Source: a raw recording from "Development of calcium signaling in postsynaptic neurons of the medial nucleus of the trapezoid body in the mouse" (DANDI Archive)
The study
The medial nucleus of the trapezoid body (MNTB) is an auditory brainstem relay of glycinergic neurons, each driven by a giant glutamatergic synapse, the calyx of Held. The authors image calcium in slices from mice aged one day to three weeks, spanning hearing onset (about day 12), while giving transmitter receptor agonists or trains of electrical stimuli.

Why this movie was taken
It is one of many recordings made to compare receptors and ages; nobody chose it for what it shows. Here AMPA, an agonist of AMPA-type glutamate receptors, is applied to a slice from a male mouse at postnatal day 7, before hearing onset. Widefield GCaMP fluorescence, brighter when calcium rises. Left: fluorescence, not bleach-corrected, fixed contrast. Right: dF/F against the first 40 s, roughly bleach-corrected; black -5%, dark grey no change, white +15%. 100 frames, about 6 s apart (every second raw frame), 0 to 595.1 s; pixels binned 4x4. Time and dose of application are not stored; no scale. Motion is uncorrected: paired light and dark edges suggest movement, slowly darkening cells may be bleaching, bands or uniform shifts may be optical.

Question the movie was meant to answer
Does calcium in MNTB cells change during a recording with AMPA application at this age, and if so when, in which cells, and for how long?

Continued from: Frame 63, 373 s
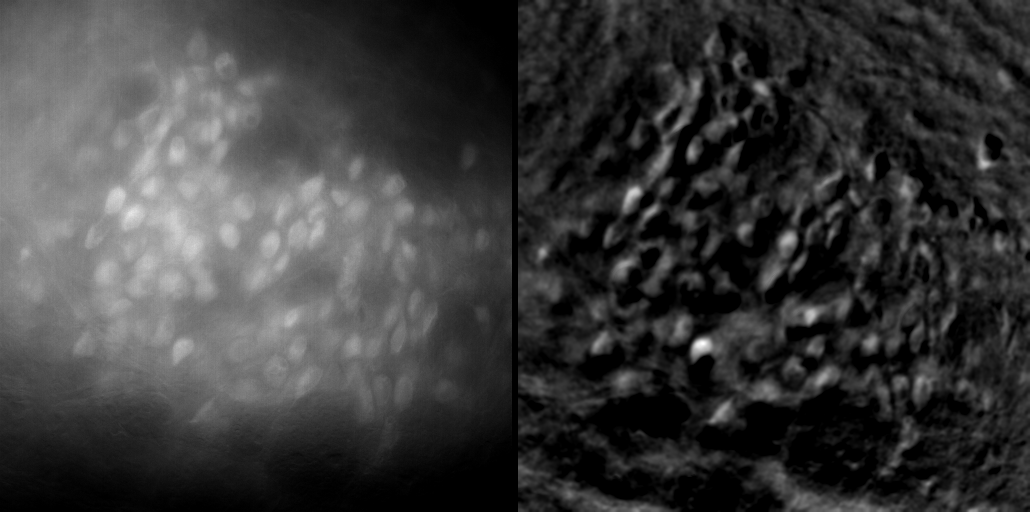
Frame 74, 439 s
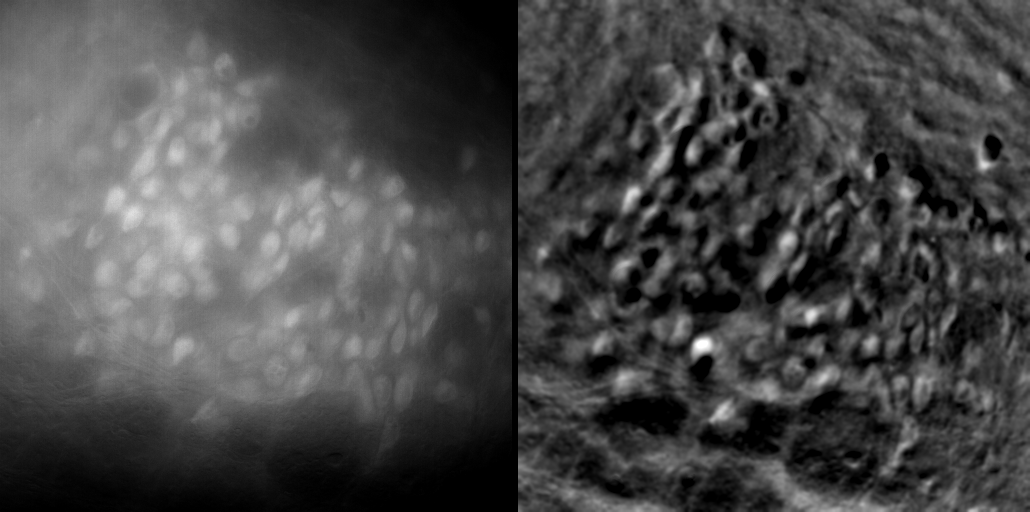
The MNTB neurons still show no shared calcium rise by 439 s, and no new soma fills convincingly. The second principal neuron stays bright and full, so its probable elevation has now lasted about two and a half minutes with no clear recovery. If this is calcium, entry is being matched by removal for far longer than one burst would require, as in maintained depolarisation or impaired clearance. So flat a plateau could also come from a soma that has stayed in a new focal position. The first neuron and the elongated upper one do not rise again but keep fading slowly, as calcium clearance or a slow loss of focus would produce. The low soma keeps its bright body and dark border.

Cell-poor tissue brightens for a single frame at 397 s, is back by 403 s, and brightens again by 439 s, this time with the nucleus included, so the light path probably changed again. Some somata in the upper and lower nucleus also gain stronger edges at 439 s, suggesting a further small shift or focus change rather than a late AMPA response.

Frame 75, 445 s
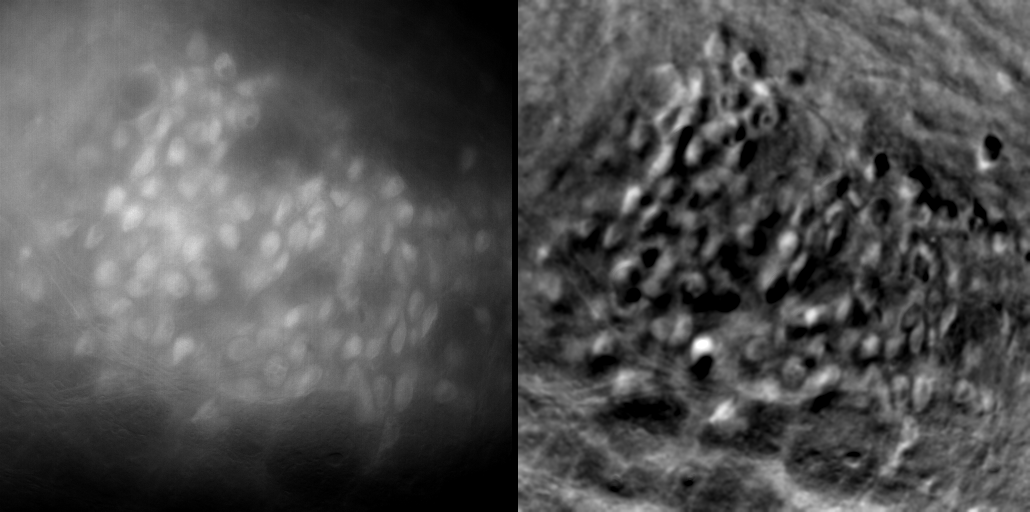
The MNTB neurons do not visibly change their calcium between 439 and 445 s, and there is still no shared rise. The second principal neuron keeps its full, bright soma and the low soma its bright body with a dark border, neither gaining nor fading. The other somata keep the edges that had strengthened by 439 s, so the tissue seems to have stayed in that position. If the second neuron's signal is calcium, entry and removal remain balanced, but one more steady frame cannot separate that from a lasting focus change.

The cell-poor tissue above and below the nucleus brightens again, while the somata barely follow. An isolated cell and a thin, process-like structure below the nucleus lighten slightly too, but so does the tissue around them, so this is probably the recurring illumination change and not a late response to AMPA.

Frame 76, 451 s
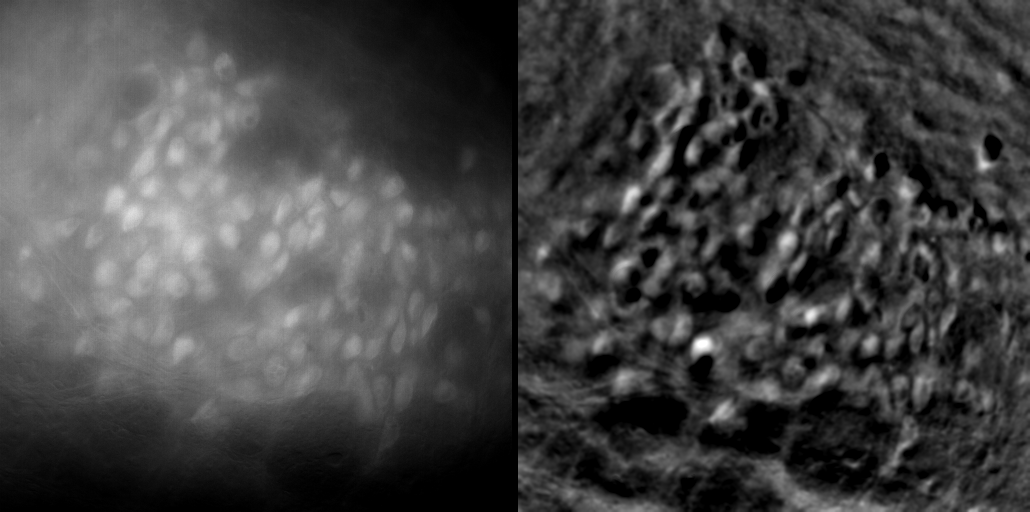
The MNTB neurons do not visibly change their calcium between 445 and 451 s, and there is still no shared rise. Somata and neuropil darken slightly together, but each soma keeps its contrast with its neighbours. The second principal neuron remains full and bright, so if its signal is calcium, entry and removal are still balanced after more than two and a half minutes; a lasting focus change would look the same. The low soma keeps its bright body and dark border, and the other paired edges stay in place, so the tissue has not visibly moved.

The cell-poor tissue above and below the nucleus dims abruptly, reversing its recent brightening and repeating the earlier dips. The isolated cell and thin process below the nucleus lose their slight gain along with their surroundings, which supports reading that gain as an illumination change. Neither the gain nor its loss is therefore evidence of AMPA acting or washing out.

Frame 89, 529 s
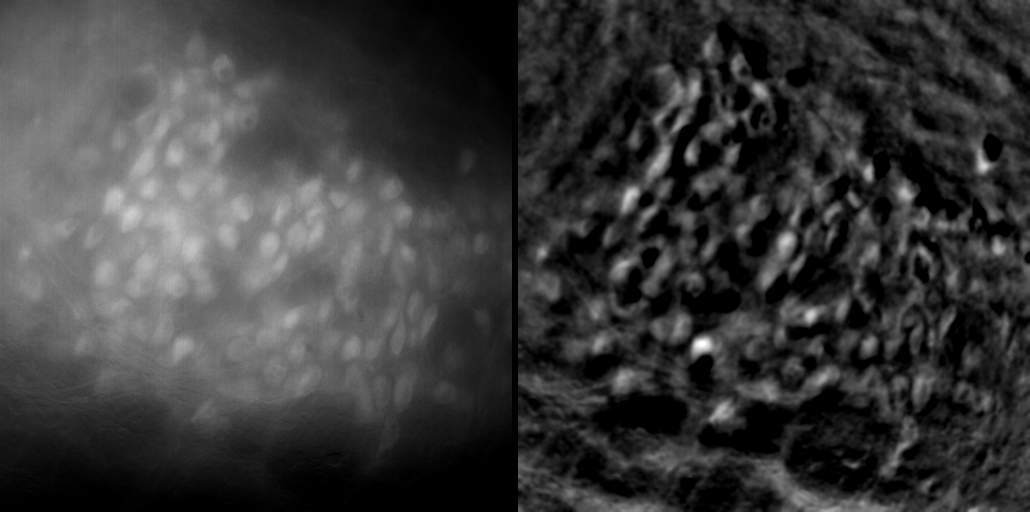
Some of the MNTB neurons that rose earlier have now recovered. The first, central neuron returns to about its level before the rise by 517 s, and the elongated upper soma loses most of its gain, so both take about five minutes. Calcium clearance, perhaps as AMPA washes out, would do this, though several somata also blur slowly, which adds to the fading. The second neuron does not recover: it still stands above its surroundings as strongly as before, about four minutes after it filled. Maintained depolarisation or impaired clearance could hold calcium up that long, but so flat a plateau also allows a lasting focus change, so its elevation is better called possible than probable.

There is no shared response through 529 s. The soma just above the first neuron brightens slightly from about 523 s, too little yet to read. Somata and neuropil darken together, more clearly from about 505 s, which is more likely residual bleaching or a slow change in light path or focus than calcium leaving all the cells. The low soma keeps its bright body and dark border.

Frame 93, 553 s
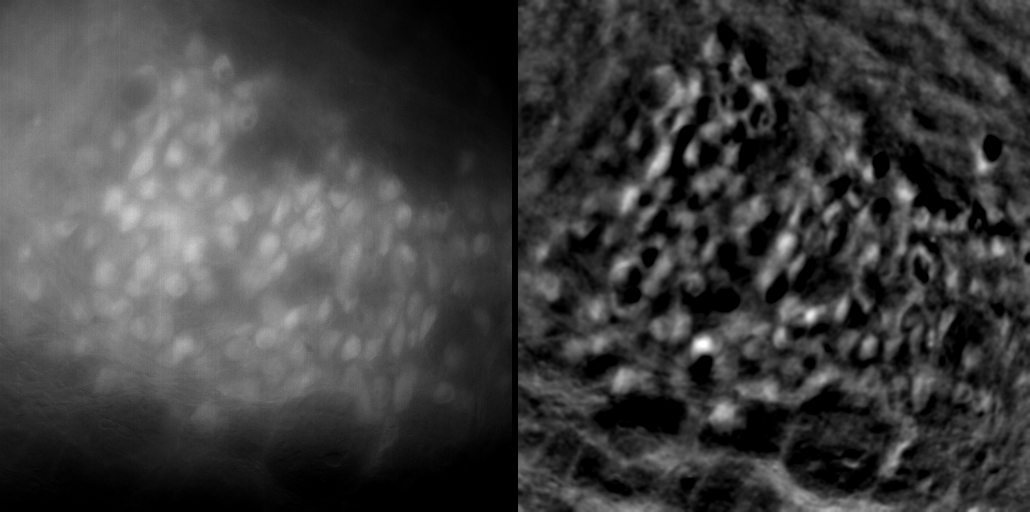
Two MNTB somata probably gain signal late, while most do not change. The soma just above the first neuron, which had stayed flat all along, brightens from about 523 s and levels off near 541 s, about 3% up on its surroundings. A soma in the lower nucleus gains about 3% between 523 and 553 s. Both brighten as whole cells with no matching loss beside them, and the upper one does not sharpen, so a late calcium rise is possible. Slow drift has been bringing other somata into view at this stage, however, so refocusing is about as likely, and neither rise can be tied to AMPA.

The other somata keep their contrast; no abrupt tissue shift stands out between 535 and 541 s, only the small drift seen in the frames before. The second principal neuron and the low soma stay bright, neither rising nor recovering. Sustained calcium elevation remains possible in both, but so does a lasting focus change. The nucleus brightens slightly by 553 s, somata and neuropil together, so this is probably optical. There is no late response shared by the neurons.

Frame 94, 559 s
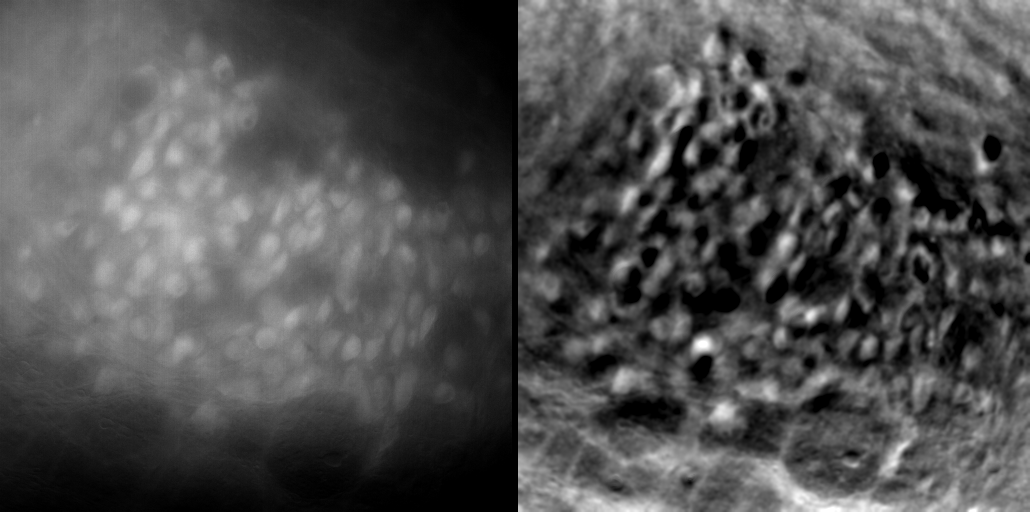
The MNTB neurons do not visibly change their calcium between 553 and 559 s, and there is still no shared rise. The second principal neuron and the low soma stay bright, the latter with its dark border, and neither shows the recovery expected if calcium were now being cleared. The two somata that gained signal by 541-553 s, one above the first neuron and one low in the nucleus, keep their gain, as slow clearance or a settled focus would both allow.

The cell-poor tissue above and below the nucleus brightens abruptly within this one frame, by about 5%, while the somata and the neuropil among them do not follow. The thin process below the nucleus lightens only along with its surroundings. This repeats the earlier one-frame steps, so a small change in how the field is lit is more likely than calcium entering neuropil or a late effect of AMPA.

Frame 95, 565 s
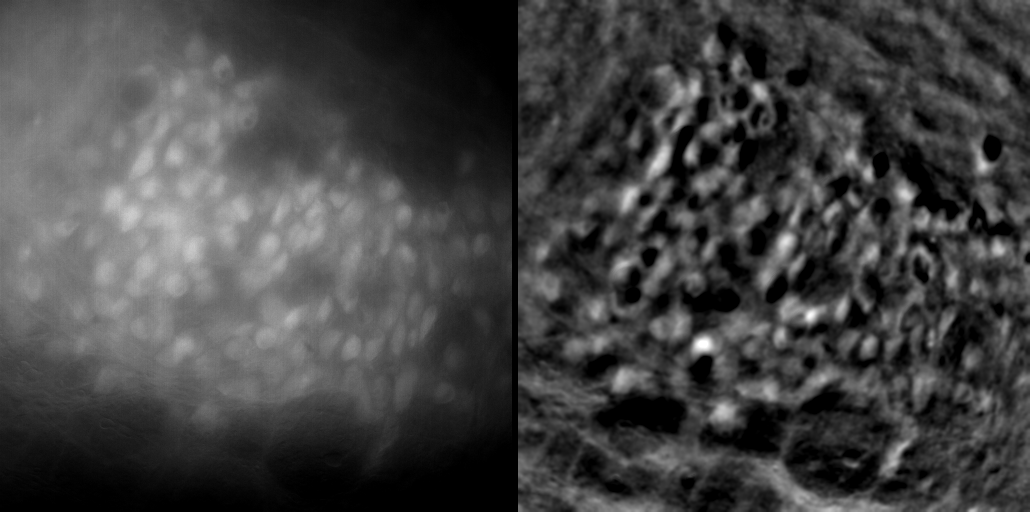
The MNTB neurons do not visibly change their calcium between 559 and 565 s, and there is still no shared rise. The second principal neuron and the low soma stay as bright as before, the latter with its dark border, so neither shows the recovery expected if calcium were now being cleared. The paired edges of the other somata also hold their places, so the tissue has not visibly moved.

The cell-poor tissue above and below the nucleus dims abruptly, undoing the brightening of one frame earlier, while the somata and the neuropil among them keep their level. The isolated cell and thin process below the nucleus darken slightly with their surroundings but remain distinct. Cells and background in these strips change alike, whatever their brightness, which supports a change in how that part of the field is lit. Calcium leaving the neuropil, or AMPA washing out, would not be expected to spare the neurons that carry the receptors.

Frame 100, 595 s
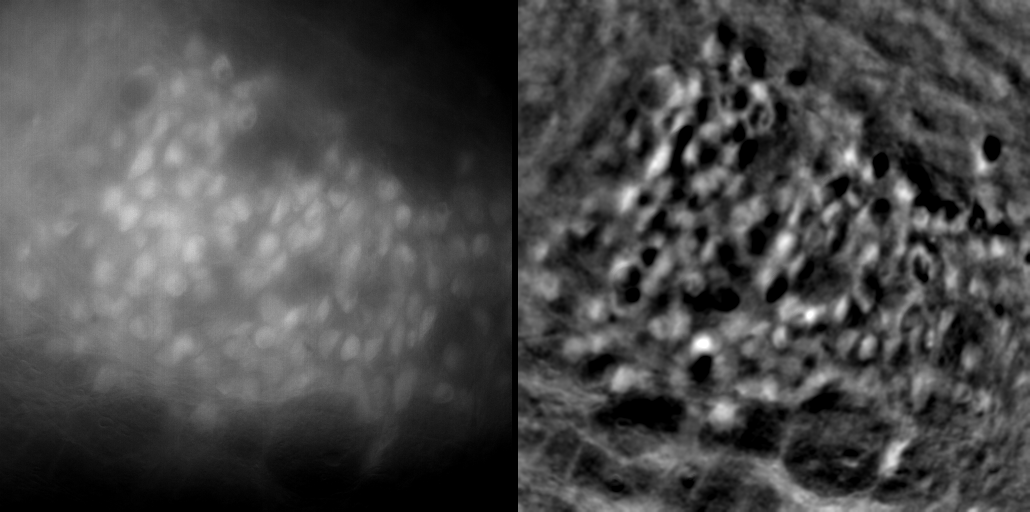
The MNTB neurons end the recording without a further calcium rise or a shared response. From 565 to 595 s the somata and neuropil barely change. The second principal neuron, the low soma and the two somata that gained signal late stay bright, and the other paired edges persist, so the tissue has moved little and none of these cells shows recovery. The cell-poor tissue lightens slightly with the nucleus, again probably through the light.

Over the whole movie, at least six principal neurons brightened one after another between about 150 and 260 s. The large oval, elongated upper and central somata rose clearly within a few frames and fell back over minutes, the best candidates for calcium entry and clearance. The second neuron rose and never recovered; the low soma's gain goes with displacement and sharper focus. None of these can be tied to AMPA with certainty without its application time. The lack of a rise in most somata does not show that they lack AMPA receptors: in other work, receptors at this synapse before hearing onset are calcium-permeable and almost free of GluA2 [PMC6961283]. The dose may have been low or uneven, desensitisation may have limited entry, or drift may have hidden small rises.

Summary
MNTB principal neurons are glycinergic relay cells, each driven by glutamate from a calyx of Held. AMPA bypasses the calyx; it can raise calcium through depolarisation and voltage-gated channels, and directly, since synaptic AMPA receptors here are calcium-permeable and almost free of GluA2 before hearing onset [PMC6961283]. The neurons start quiet. The whole field dims to a minimum at 108 s and partly recovers, probably optically. Then single neurons brighten in turn: an oval soma from about 156 s and again at 204 s, a larger oval one abruptly at 198-204 s, a lateral one briefly at 210-216 s, an elongated upper one by 228 s, a fainter central one by 240 s and the central neuron by 252-258 s. The clearest gains are 5-8% of the surroundings; the central and upper neurons take about five minutes to fade. A second neuron climbs from 250 to 301 s and stays bright. The low soma moves upward by roughly one soma width and sharpens, which explains most of its signal. Two more somata gain about 3% at 523-553 s, perhaps through focus. Repeated one-frame steps affect only strips above and below the nucleus, bright and dim tissue nearly alike, so they are optical.

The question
Yes, in a minority of cells. At least six principal neurons probably raised calcium, at staggered times between about 150 and 260 s, for under half a minute (the lateral soma) to several minutes; one stayed raised. Most somata show no rise that can be separated from drift. Tissue above and beside the nucleus also brightens by 3-5% between about 180 and 216 s and fades; neuropil or glial calcium is possible. The application time is not stored, but the timing fits AMPA: two other P7 slices given AMPA brighten across the field from about 145-150 s, by 7-9%, and a P13 slice fills many somata at 150-210 s, whereas an electrically stimulated slice from this animal shows no such series. AMPA is therefore the likely cause, with a weaker and patchier response here. Small or brief responses could be hidden by drift, bleaching and 6 s sampling, so receptor absence cannot be concluded.

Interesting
1. The responses are staggered over more than 90 s and neighbours often stay flat. Uneven drug access, receptor density or excitability could do this. My confidence that the abrupt rises are calcium is high, and that AMPA caused them moderate. Repeat with timed puffs, faster imaging and a calcium-insensitive reference; then NBQX, NASPM for GluA2-lacking receptors, calcium-channel blockers, and cyclothiazide to limit desensitisation.

2. Recovery differs: the lateral soma clears within half a minute, the upper and central neurons over minutes, the second not at all. The second may be damaged or overloaded, or may have changed focus, though it did not sharpen as it rose. A viability dye after washout would help.

3. The tissue deforms unevenly. The low soma moves upward while the isolated cell at the far upper edge moves down and inward. More than half of the low soma's travel comes before 150 s, so AMPA-induced swelling is unlikely to start it. I am confident of the movement, not its cause. Many other somata become distinct late, probably as drift shows a deeper layer. Compare vehicle and AMPA with z-stacks and a structural dye.

